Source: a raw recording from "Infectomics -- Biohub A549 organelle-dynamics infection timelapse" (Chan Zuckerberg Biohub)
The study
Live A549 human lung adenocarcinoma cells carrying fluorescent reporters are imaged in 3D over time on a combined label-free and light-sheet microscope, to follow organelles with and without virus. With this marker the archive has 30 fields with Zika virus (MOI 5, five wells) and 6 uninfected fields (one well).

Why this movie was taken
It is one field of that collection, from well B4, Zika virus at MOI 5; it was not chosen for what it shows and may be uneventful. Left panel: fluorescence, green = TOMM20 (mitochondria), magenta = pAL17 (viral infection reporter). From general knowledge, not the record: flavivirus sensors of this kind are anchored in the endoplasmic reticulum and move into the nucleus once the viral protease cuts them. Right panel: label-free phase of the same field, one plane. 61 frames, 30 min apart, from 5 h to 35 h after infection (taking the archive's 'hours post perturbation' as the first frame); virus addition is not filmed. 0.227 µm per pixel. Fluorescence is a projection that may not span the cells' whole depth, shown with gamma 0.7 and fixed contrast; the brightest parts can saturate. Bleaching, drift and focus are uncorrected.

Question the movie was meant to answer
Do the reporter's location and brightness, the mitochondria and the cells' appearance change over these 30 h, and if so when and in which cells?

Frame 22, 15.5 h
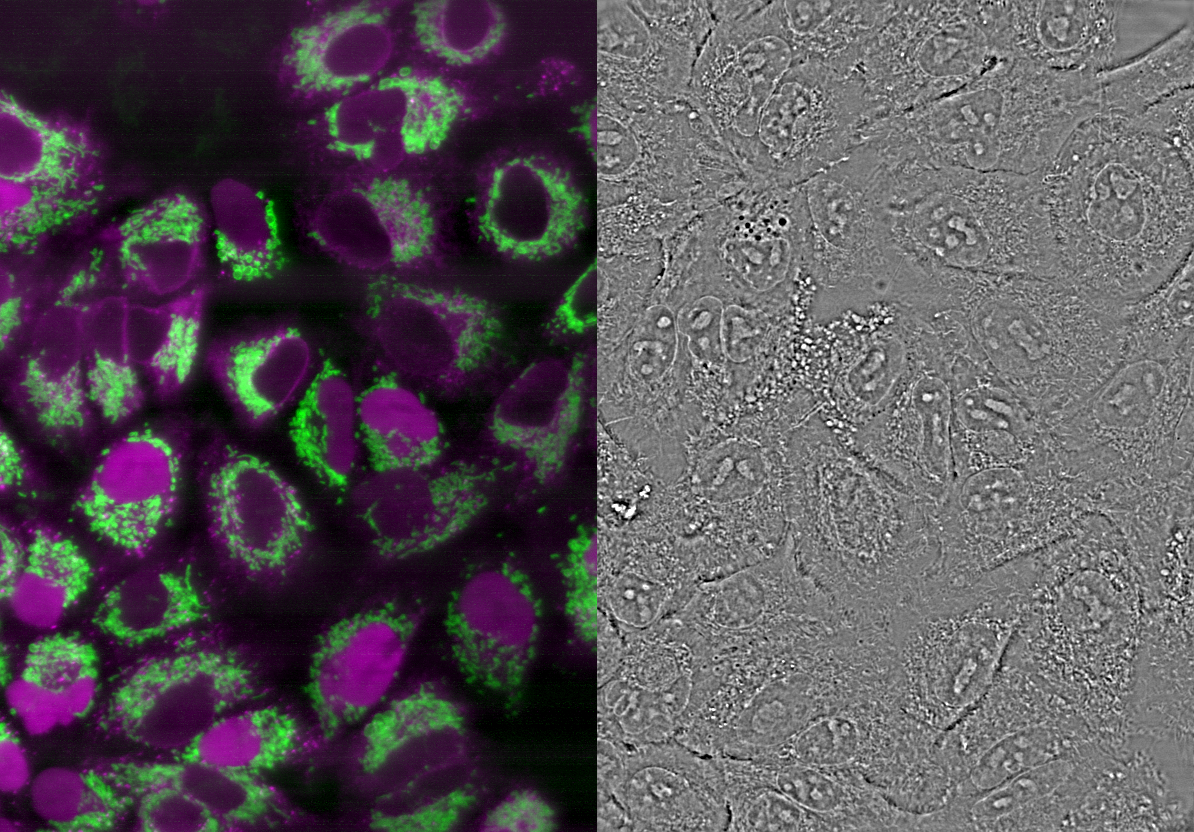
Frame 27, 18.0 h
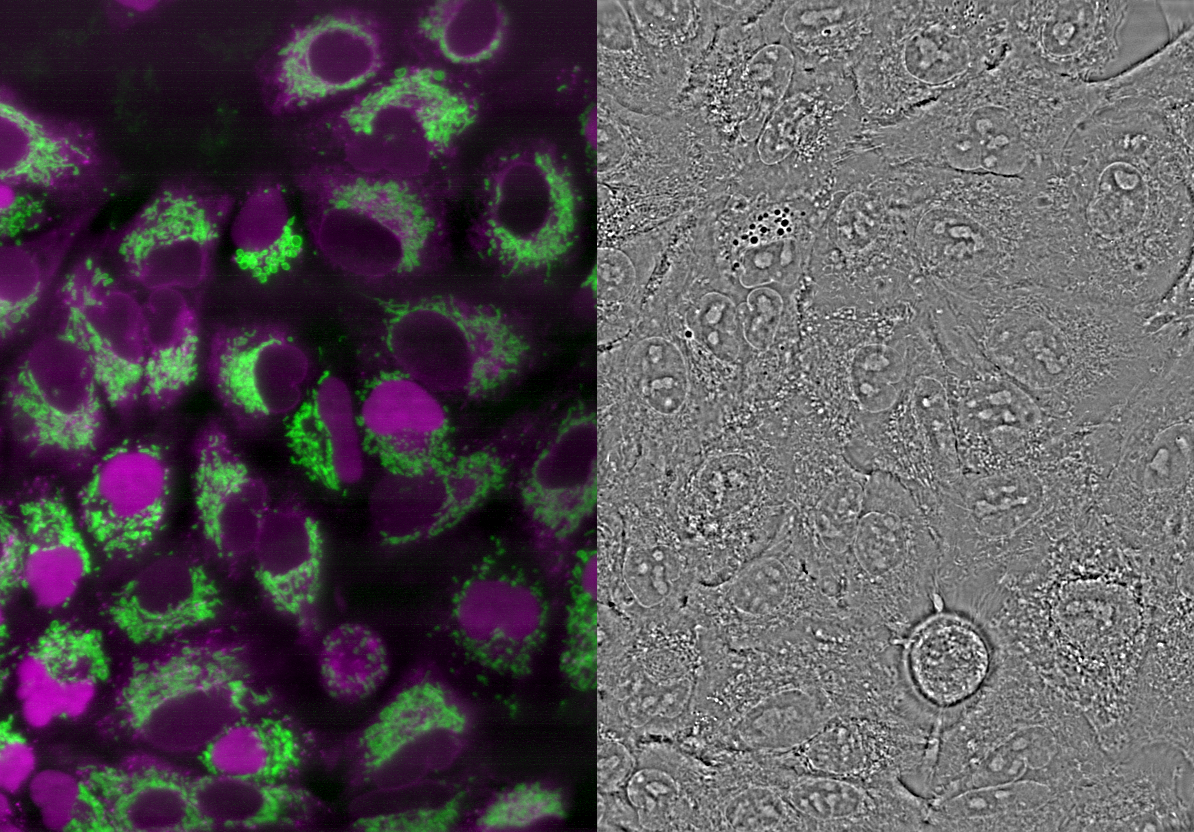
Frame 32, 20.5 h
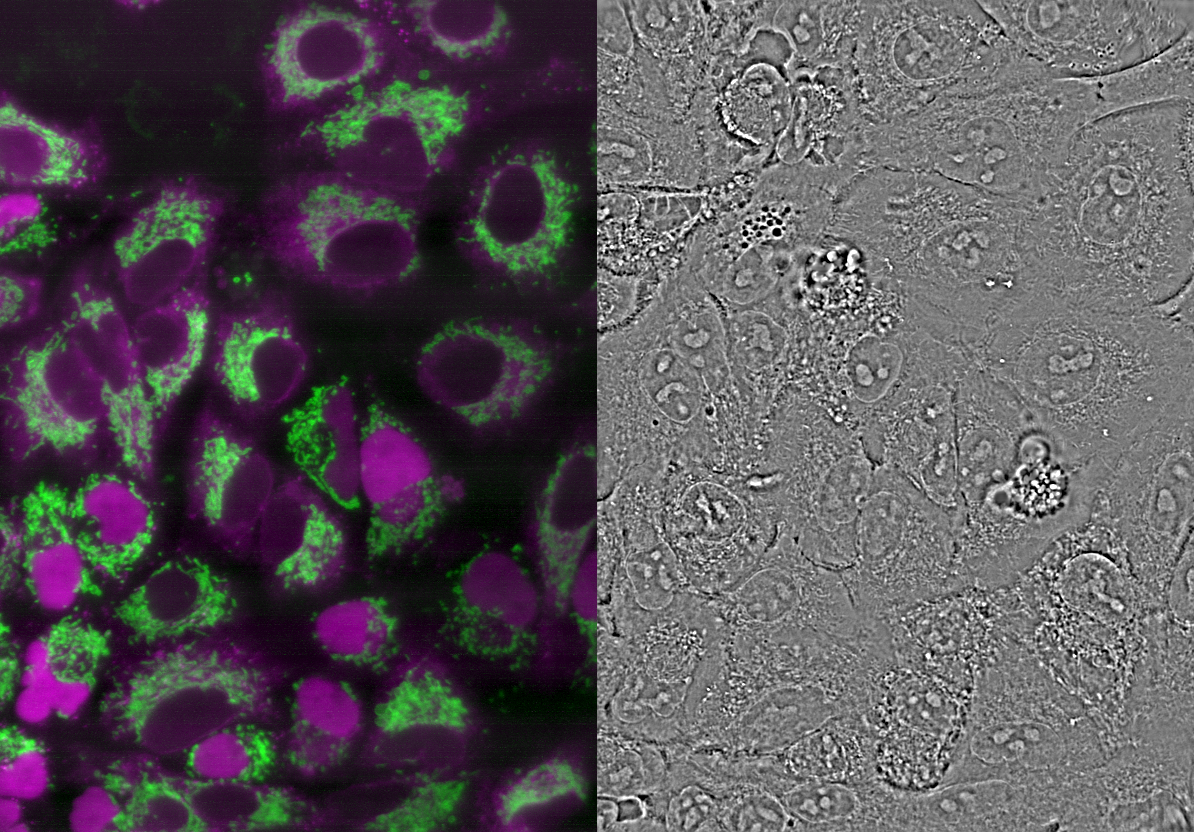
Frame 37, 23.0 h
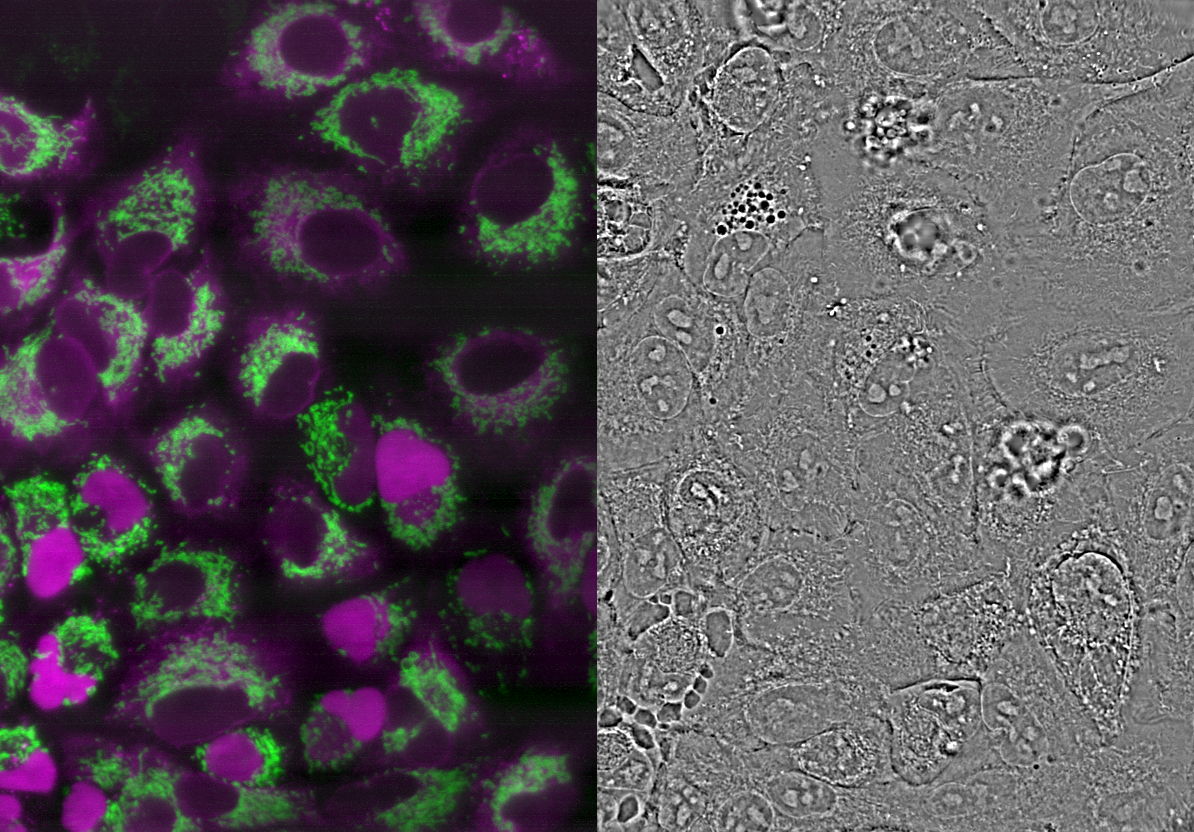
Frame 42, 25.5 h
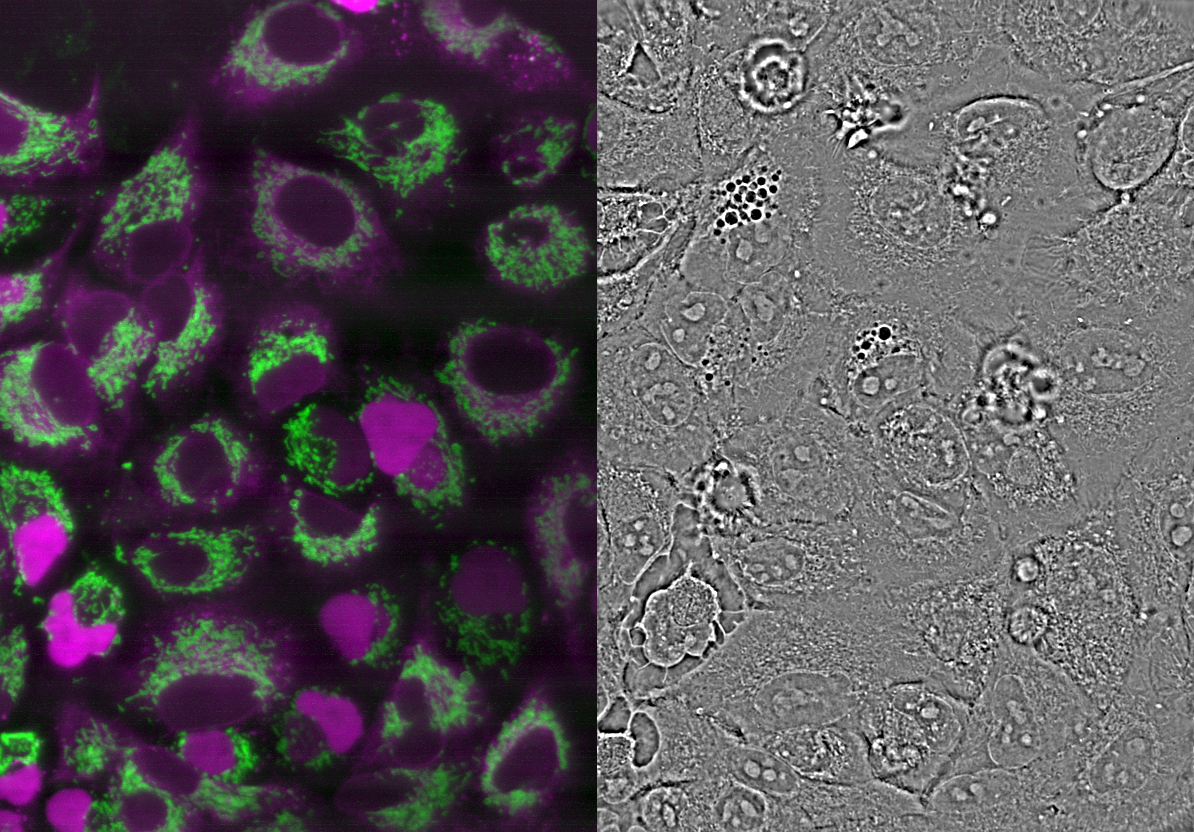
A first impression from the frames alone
Dense dark vacuoles grow for 20 h in a living cell whose nucleus stays dim. Seen: round dark vacuoles appear beside the nucleus from about 14.5 h and become a close-packed raft by 27 h. The raft stretches as the cell elongates, and the cell is alive at 35 h. TOMM20 threads are pushed into a net around the vacuoles, which have no TOMM20 rim, and the nucleus shows only an outline of reporter. Established: Zika can cause ER-derived vacuolation in other cells. Inference: this is either a virus effect uncoupled from reporter cleavage, a cell with too little cleavable sensor, or a non-viral endosomal or macropinocytic swelling. The long survival argues against rapid vacuole-driven death.

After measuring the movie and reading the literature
Growing vacuole clusters in cells lacking infection signal
In cultures exposed to Zika virus, two of the three cells that were packed with fluid-like bubbles never showed the infection sensor in the nucleus during filming, one of them forming its bubbles over 20 hours and staying alive, but the cause of the bubbles is untested.

Untested, first: no label here identifies the vacuoles or viral RNA, so whether they are endosomal or ER-derived, and whether the target is infected, stays open. The control is effectively one well.

The observation itself is real. After a division at 9.5-10.0 h, the upper daughter gains tiny dark dots beside its nucleus at about 14-14.5 h. Over 20 h they become a packed raft: counted vacuoles go from 1 to 30 and dark area from about 0.6 to 62 um2. Mitochondria form a net whose holes match the vacuoles. The cell is intact at 35 h, and its nucleus never fills with reporter, though it ends slightly above a few sampled uninfected nuclei (89 against 10-71) after a small late rise from 59. It has sensor in its envelope and cytoplasm.

Across four Zika fields I followed three cells with dense rafts; two stayed reporter-negative. One is the target. The other, in well A4, has a complete raft at the first frame, 5 h, and keeps it to 35 h, although its sensor level is low. The third forms vacuoles as its nuclear reporter rises from 92 to 329, and its vacuole area later shrinks. The target's sister also turns positive, with a few vacuoles. Two uninfected fields hold no dense raft but at least two cells with sparser dark vacuoles. The numbers cannot show an excess with virus, or exclude it.

I favour swollen endolysosomal or macropinocytic compartments not requiring productive infection (about 50%), mainly because of the A4 raft at 5 h and the milder vacuoles in controls. Zika-driven vacuolation with a late or undetected reporter remains a strong rival (about 30%). The ER test does not decide: no sharp sensor rim is visible, but the averaged profile has a small maximum just outside the vacuoles.

One phase plane could hide rafts and a projection could blur rims, but neither could produce a raft that lasts 40 frames, travels with its cell and matches mitochondrial holes.

No paper accompanies the record. Vacuolation with paraptosis-like death is known for Zika (PMC7508361, opened; Monel et al., not openable). What is left is a modest live case: long survival with vacuoles and a dim nucleus. Dextran, LAMP1 and ER labels with viral RNA staining in the same cells, and a blind count over all 36 fields, would settle it.

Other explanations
1) Zika-driven vacuolation with reporter cleavage late or below detection (about 30%). For: one dense-raft cell and the target's sister turn positive; Zika vacuolation is established in other cells (PMC7508361); ER origin not excluded. Against: the A4 raft at 5 h, 20 h without nuclear filling in the target, and many reporter-positive cells without rafts (not counted).
2) Bystander or uptake response to debris or conditioned medium (about 12%). For: infected wells hold much debris and a cell dies beside the target at about frame 32. Against: target onset at frames 19-20 precedes that death.
3) Too little sensor (about 3% for the target, open for the A4 cell, whose reporter is low throughout). Against: the target's envelope and cytoplasm are labelled.
4) Lipid droplets, swollen mitochondria or optical artefact (about 5%). Against: dark contrast, matching TOMM20 holes, no tight TOMM20 rim, while a neighbour in the same frames has ringed mitochondria.

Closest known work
Nearest opened: PMC7508361 (passages). Zika-infected human myoblasts show strong vacuolation and ER changes by EM at 48 h, with caspase-independent, paraptosis-like death. Same: vacuolation in Zika-exposed human cells. Differs: cell type; no live single-cell reporter; here the target is A549, reporter-negative and survives at least 20 h. Left as new: only that single-cell time course and the reporter-negative state in 2 of 3 dense-raft cells.
PMC5470047 (Monel et al. 2017, Zika cytoplasmic vacuolization and paraptosis-like death): requested, NOT openable, known here only by citation; probably the closest work, and whether it covers A549 or reporter-negative cells is unchecked.
PMC9640912 (opened, passages): dengue ER-anchored protease sensor, nuclear entry from about 8 h; same sensor principle.
PMC13288479 (opened, passages): Zika and West Nile replication vesicles cluster beside the nucleus in A549; same site, immunostained vesicles rather than micron-sized lucent vacuoles.
PMC11496782 (opened, passages): label-free imaging of Japanese encephalitis virus-infected Vero cells; method neighbour.
PMC9555206 (not opened, abstract opening only): Zika-induced vacuoles in neural progenitors.
PMC10803372, PMC11171791, PMC6150535 (not opened, abstract openings only): PIKfyve-related endolysosomal vacuolation, a non-viral route.

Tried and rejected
A strict circularity count rises in the main movie (0 to 28-34) but undercounts the touching vacuoles in A4, so was not used for rates between movies. A local cluster detector found all 3 dense rafts as positive controls, but ranked debris and dying cells equally high, so candidates were judged by eye. A late irregular dark cluster in A4 and one at the lower-left edge of the main field at frame 61 were not counted or followed; including them could change 2 of 3. The ER-rim test is dropped as evidence against ER origin because the averaged profile has a small maximum outside the vacuoles. The family claim is reduced to a lead because other divisions were not scored.
Data form: phase is one plane, so a raft leaving focus could be missed, including in controls, and vacuole number and area are lower bounds. Fluorescence is a projection that may blur a membrane rim or miss part of a cell. Gamma and 8-bit contrast limit the dim nuclear values; field-median reporter falls from 109 to 76 over frames 12-61, so a weak rise could be masked. None of these could create a raft that persists over 40 frames, moves with its cell and matches holes in TOMM20.

